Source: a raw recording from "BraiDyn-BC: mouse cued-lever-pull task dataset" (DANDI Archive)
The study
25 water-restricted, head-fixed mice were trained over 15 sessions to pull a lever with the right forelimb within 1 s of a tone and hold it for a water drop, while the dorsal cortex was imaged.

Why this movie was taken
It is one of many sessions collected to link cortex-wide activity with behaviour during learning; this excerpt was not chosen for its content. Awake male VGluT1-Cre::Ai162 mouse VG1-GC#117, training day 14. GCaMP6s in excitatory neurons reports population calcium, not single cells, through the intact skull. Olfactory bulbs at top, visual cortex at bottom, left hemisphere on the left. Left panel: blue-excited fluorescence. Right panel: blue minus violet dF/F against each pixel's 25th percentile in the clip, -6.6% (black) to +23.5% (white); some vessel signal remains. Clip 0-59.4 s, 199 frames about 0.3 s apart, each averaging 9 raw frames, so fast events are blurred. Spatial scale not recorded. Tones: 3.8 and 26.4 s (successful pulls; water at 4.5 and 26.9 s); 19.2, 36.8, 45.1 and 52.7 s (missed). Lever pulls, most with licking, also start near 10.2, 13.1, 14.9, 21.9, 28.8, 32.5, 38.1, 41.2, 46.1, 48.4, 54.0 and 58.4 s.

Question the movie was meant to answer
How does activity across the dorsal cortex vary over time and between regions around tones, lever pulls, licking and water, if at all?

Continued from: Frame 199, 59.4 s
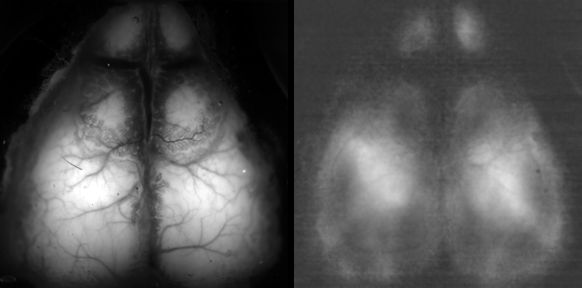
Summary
Excitatory neurons of the dorsal cortex worked as a linked bilateral network, repeatedly moving between near-global activity and near-global quiet. These states followed body movement: cortical activity averaged over 2 s rose and fell with the load sensor (correlation about 0.8), and the quiet periods near 8.4, 24.6, 31.2 and 56.7 s came as the mouse became still. Around several pulls, frontal motor and lateral somatosensory cortex rose together in both hemispheres (13.2, 32.4, 41.1, 58.2 s). Activity then concentrated in paired mid-level foci, probably limb or trunk somatosensory cortex (11.4, 33.6, 42.0, 59.4 s), as if movement drive were followed by body feedback; across the clip the foci trailed frontal cortex by roughly 0.3-0.6 s. The left side was often stronger (28.5, 49.2, 55.2 s), fitting right-forelimb feedback, but strong right activity implies posture, licking or other limbs.

Shutdowns often began in frontal cortex and moved backward (24.0-24.6, 30.0-31.2, 50.4-51.6 s), probably through lost drive plus inhibition, with blood volume perhaps deepening them. Lead-ups varied: frontal and lateral cortex built up in a still mouse at 37.5-37.8 s, posterior cortex led at 32.1 s and visual cortex at 40.8 s, while no slow build-up preceded the 58.4 s pull. The olfactory bulbs rose and fell after the mid-level foci, with a lag of about 0.6-0.9 s.

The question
The movie answers this partly. Activity clearly varies over time and between regions: compare the frontal and lateral surge with dim foci at 41.1 s with the focus-dominated states at 16.5 and 59.4 s. Pulls coincide with broad activity, with or without a tone or water (4.5, 10.8, 27.0, 54.6 s), although the 28.8 s pull added little to ongoing activity. Body movement explains much of the broad activity, which can persist without lever or licking (16.5 s), in line with widespread movement-related cortical activity in other mice (PMC8324299, PMC8285666). No consistent tone response is resolved. Lateral and visual cortex rose between tone and pull at 3.9 s, and frontal cortex from 36.9 s, but little followed the 19.2 and 26.4 s tones and activity fell after the 52.7 s tone. Licking, reward and pulling overlap, only two trials succeeded, and averaging blurs onset, so their contributions cannot be separated. Vessel signals add uncertainty to amplitudes.

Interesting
First, visual or posterior cortex rose before several pulls (32.1, 40.8, 53.7 s) but stayed low at 58.2 s. This could reflect arousal, eye movement or visual input. I am moderately sure of the pattern, unsure of the cause. Pull-aligned averages with pupil and face video, compared with matched no-pull periods, would test it.

Second, paired frontal and lateral fields became active around silent mid-level foci while the load sensor was near its floor and no licks were recorded (20.1-21.6, 37.5, 52.5 s). Some episodes led into a pull and one faded more than a second before the next. This could be preparation, facial movement without licking, or a resting pattern. Confidence is high for the pattern, low for its role; face video and many trials with and without a following pull would separate these.

Third, the bulbs lagged the mid-level foci (33.0, 41.7, 50.1 s), and the same order, with lags of about 0.3-0.6 s, holds in three other clips of the dataset, including a second mouse. I am fairly confident of the lag. Post-movement sniffing could explain it, but so could slow blood signal, with low confidence in either. Recording respiration, and testing whether bulb signals survive better blood correction or calcium-insensitive fluorescence controls, would help.

